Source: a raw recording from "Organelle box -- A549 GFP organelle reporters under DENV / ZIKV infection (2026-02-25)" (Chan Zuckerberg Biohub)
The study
Live A549 human lung adenocarcinoma cells, each well carrying one GFP-tagged organelle marker, were imaged in 3D every 6 h on a spinning-disk confocal in two uninfected wells, a Dengue-virus well and a Zika-virus well. The collection allows an organelle marker to be compared across these conditions.

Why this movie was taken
It is one of 18 uninfected control fields for this marker (wells A2 and B2), here from well A2; nobody chose it for what it shows. Left: GFP-tagged MAP1LC3B, a marker for autophagosomes, as a maximum projection that may not span the cells' whole depth, reduced in size, gamma 0.7, with fixed contrast; the brightest parts can saturate. Right: label-free phase, one plane, reconstructed from brightfield. There is no nuclear, membrane or infection channel. Scale 0.352 µm per pixel. Only 4 frames, at 0, 6, 12 and 18 h after the first frame; cells can move, divide or detach unseen between them. Bleaching, drift and focus are not corrected. Fields of one well may overlap and are not independent replicates.

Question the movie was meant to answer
Without virus, how do the MAP1LC3B signal and its distribution, and the number, shape and arrangement of the cells, compare from frame to frame over 18 h?

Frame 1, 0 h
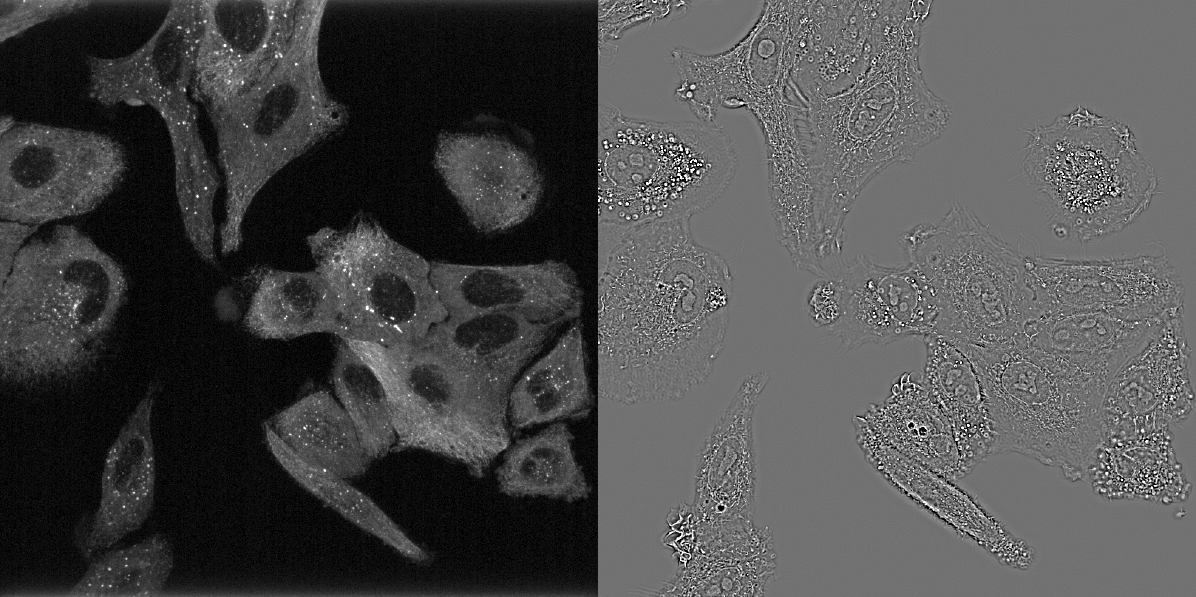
These uninfected A549 cells are running autophagy at what looks like a modest level, with most MAP1LC3B still in reserve. In autophagy generally, cytosolic LC3-I is joined to phosphatidylethanolamine, and the resulting LC3-II coats the growing membrane that engulfs cytoplasm. The closed autophagosome then fuses with lysosomes, where acid dims GFP and proteases degrade the cargo. Puncta therefore count autophagosomes present, set by both formation and clearance, and cannot alone measure flux.

Here GFP-MAP1LC3B fills the cytoplasm diffusely and leaves most nuclei dark, while small puncta stud most cells. Their load varies between neighbours. A large spread cell packs a dense group into the notch of its indented nucleus, where autophagosomes commonly gather with lysosomes. One cell in the central island holds fewer but brighter bodies around its nucleus, including a rod nearly 4 µm long, so aggregates of the tagged protein or joined autophagosomes are possible there. Fine fibrous texture toward some cell margins may reflect LC3 bound to microtubules.

The roughly twenty cells are subconfluent, spread or spindle-shaped, in islands beside open substrate. In phase, several are packed with refractile granules, probably lipid droplets or vacuoles, without matching LC3 brightness. A small, faintly labelled rounded body beside the island could be a cell fragment. The next 18 h will show how far puncta and cell arrangement vary without virus, the baseline for judging Dengue and Zika wells.

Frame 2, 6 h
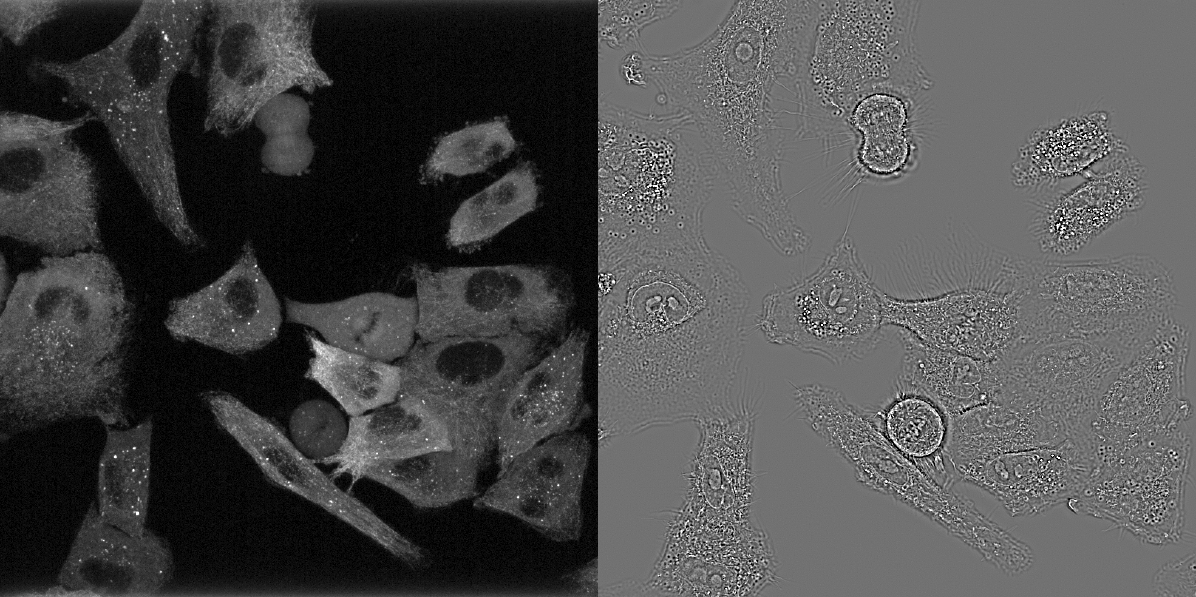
The population is proliferating: three cells are caught in mitosis. One beside the upper group is pinching into two lobes in cytokinesis. A rounded cell beside the long spindle cell and a less rounded one in the island each have a dark bar through evenly filled cytoplasm, probably aligned chromosomes excluding GFP-MAP1LC3B after nuclear envelope breakdown. In the island cell LC3 is about a quarter brighter just either side of the bar than in the rest of the cytoplasm, and fibres are lost elsewhere; LC3 has probably moved with the microtubules into the spindle. Retraction fibres in phase still tether dividing cells. The isolated granular cell is replaced by two smaller ones joined by a thin link, most likely daughters that divided unseen.

The mitotic cells hold few or dim puncta: none bright in the cleaving cell, and in the other two about 4-6 per 1000 µm² against about 21 across all cells. CDK1 represses autophagosome initiation in mitosis in one set of studies (PMC7138195), though another finds that its phosphorylation of ULK1-ATG13 supports mitotic autophagy (PMC7282624); rounding may also lift puncta beyond the projected depth. Interphase cells keep scattered puncta, but overall density is roughly a quarter lower than at 0 h, with focus a possible contributor. The island metaphase cell lies between the same neighbours as the earlier cell with bright perinuclear bodies, so it is probably that cell, now keeping only a few bright puncta.

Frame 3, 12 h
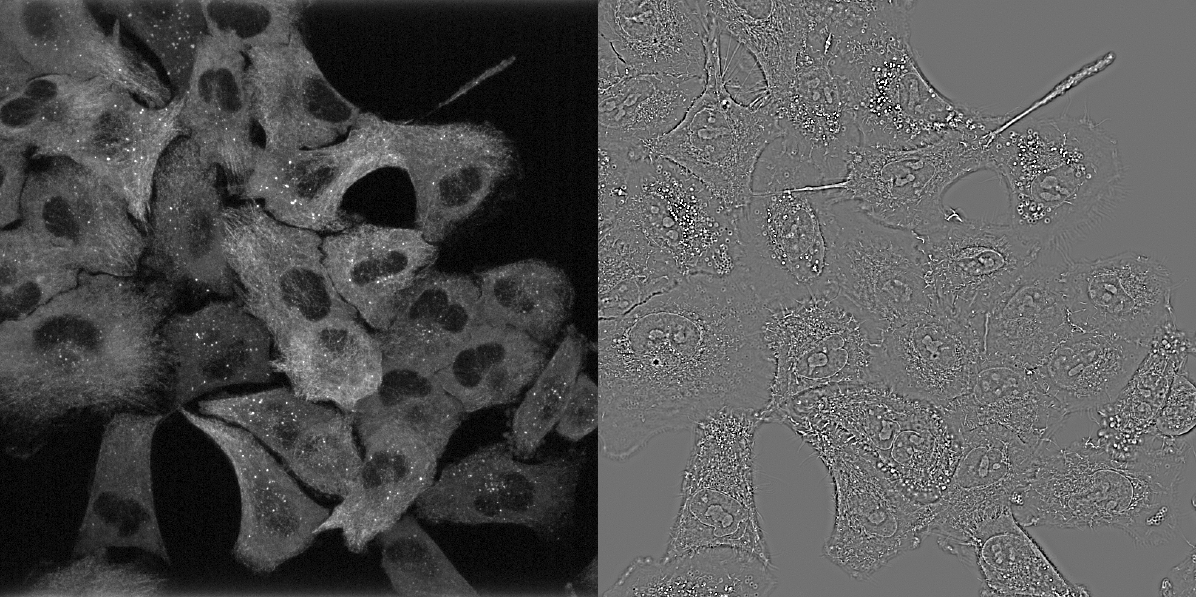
The cells have closed much of the open substrate and joined into a nearly continuous sheet, through division plus migration: labelled cells now cover about 70% of the field, up from under half six hours earlier. About thirty cells are present, and none shows a mitotic plate or cleavage, so the three dividing cells have probably finished and respread. Their daughters cannot be traced through the rearrangement. Three divisions alone would not account for the rise from about two dozen; the field has hardly shifted, so unseen divisions and cells moving in are the likelier sources. Two densely granular cells at the sheet's free edge are probably the formerly isolated pair, now incorporated. Cells arch around a remaining gap, and a thin process about 50 µm long, holding faint GFP-MAP1LC3B, extends over bare substrate, perhaps a retraction tail.

Flattened cells show fine filaments fanning to their margins and crossing over nuclei, which strengthens the microtubule-binding reading, though no tubulin marker confirms it. Puncta persist as a scattered minority of the signal, some grouped near nuclei, and still vary between neighbours. Their density per cell area is the same as at 6 h, so crowding has brought no general autophagosome build-up, although flux remains unknown.

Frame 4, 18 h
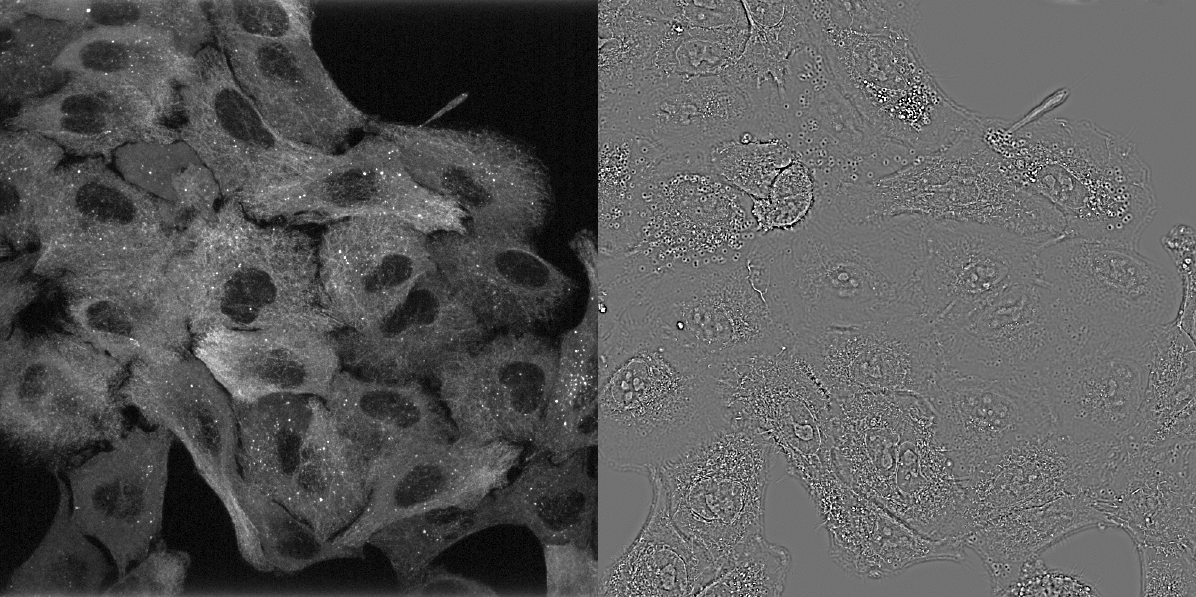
The sheet has sealed further, mainly by cells spreading and flattening into the spaces: labelled cells now cover about 85% of the field, up from about 70%. The arched gap is now covered, and many central cells look broad and low-contrast in phase, though open substrate remains along the margins. Cell number has risen little, to about thirty-five, and no clear mitotic plate or cleavage is visible. The process over bare substrate has shortened from about 50 to 25 µm, which favours a retraction tail being withdrawn.

GFP-MAP1LC3B still fills the cytoplasm, with fine filaments over several nuclei, probably along microtubules. Puncta remain sparse and uneven at an unchanged average density, although one elongated cell at the sheet's border carries many. In the large cell with the indented nucleus, the group beside the nucleus is now much dimmer than at 0 h, through clearance, dispersal, focus or bleaching. One smooth, filament-poor cell lacks a clear nuclear void, as the mitotic cells did, but shows no chromosome bar. In phase a sharply outlined rounded cell lies against it and partly over it, so the smooth cell may be entering division, dying or seen through its neighbour.

Over 18 h, uninfected cells become more crowded without a sustained general rise in autophagosomes. This baseline leaves flux unmeasured.

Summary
These A549 cells proliferate, spread and close into a sheet while their autophagosome population stays modest. Autophagy attaches LC3 to growing membranes that enclose cytoplasm and deliver it to lysosomes, so puncta reflect a balance of formation and clearance. At 0 h, about twenty cells sit in islands, with diffuse cytoplasmic GFP-MAP1LC3B, mostly dark nuclei and puncta that vary between neighbours; two cells hold conspicuous perinuclear groups. At 6 h, one cell is in cytokinesis and two others have dark bars resembling chromosome plates, one with LC3 enriched beside the bar, while a joined granular pair suggests a division that happened unseen. By 12 h, about thirty cells form a nearly continuous sheet around a remaining gap; division and migration contribute, with little sign of field drift. By 18 h that gap is covered and central cells are broad and flat, with a small further rise in number. Puncta remain sparse and uneven, and filament-like LC3 signal is widespread.

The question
The movie answers this partly. MAP1LC3B stays mainly diffuse and cytoplasmic in all four frames, with mostly dark interphase nuclei and a variable minority of puncta; the 6 h mitotic cells have few or dim ones. Typical brightness within cells barely changes. Puncta density falls by roughly a quarter from 0 to 6 h, then stays level; two other uninfected fields, one in each well, also dip at 6 h, so this may be a response to early handling or imaging, or an effect of focus or bleaching. There is no sustained rise. Cell number climbs from about 20 to 24, 32 and 35, and labelled area from 43 to 46, 71 and 86% of the field. Spread or spindle-shaped cells in islands become a flatter, more continuous sheet. Six-hour gaps prevent reliable lineages, and without lysosomal inhibition flux is unknown. One field cannot establish variation across wells.

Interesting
Mitotic cells at 6 h have smooth LC3 with few or dim puncta. Autophagosome formation may fall in mitosis, or rounding may move puncta out of the projection; the least rounded of the three is also poor in bright puncta, which argues against rounding alone. Confidence is moderate for the appearance and low for the cause. LC3 puncta can outlast their formation by about 30 min and are a poor readout of mitotic autophagy (PMC7138195), so full-depth imaging of ATG13 or WIPI2 with a DNA marker would be the better test.

LC3 forms fine filaments fanning to margins and crossing over nuclei, clearest at 12 and 18 h, and at 6 h it is about a quarter brighter on both sides of a metaphase bar, where a spindle would lie. It is probably bound to microtubules, perhaps favoured by overexpression. Confidence is moderate; tubulin co-imaging, nocodazole and endogenous-level tagging would test it.

Some cells are packed with refractile granules without matching LC3 puncta, including the isolated cell at 0 h and the likely daughters at 6 h, which suggests that both inherited them. They could be lipid droplets, vacuoles or the lamellar bodies of type II-like lung cells; lamellar bodies are less likely if these are short-term cultures, since in one long-term A549 study they were seen by day 21 but not at day 11, when lipid bodies looked uniform (PMC5085087). Confidence is high for the mismatch and low for identity; BODIPY, LysoTracker and ABCA3 labelling, with lineage tracking, would separate these.

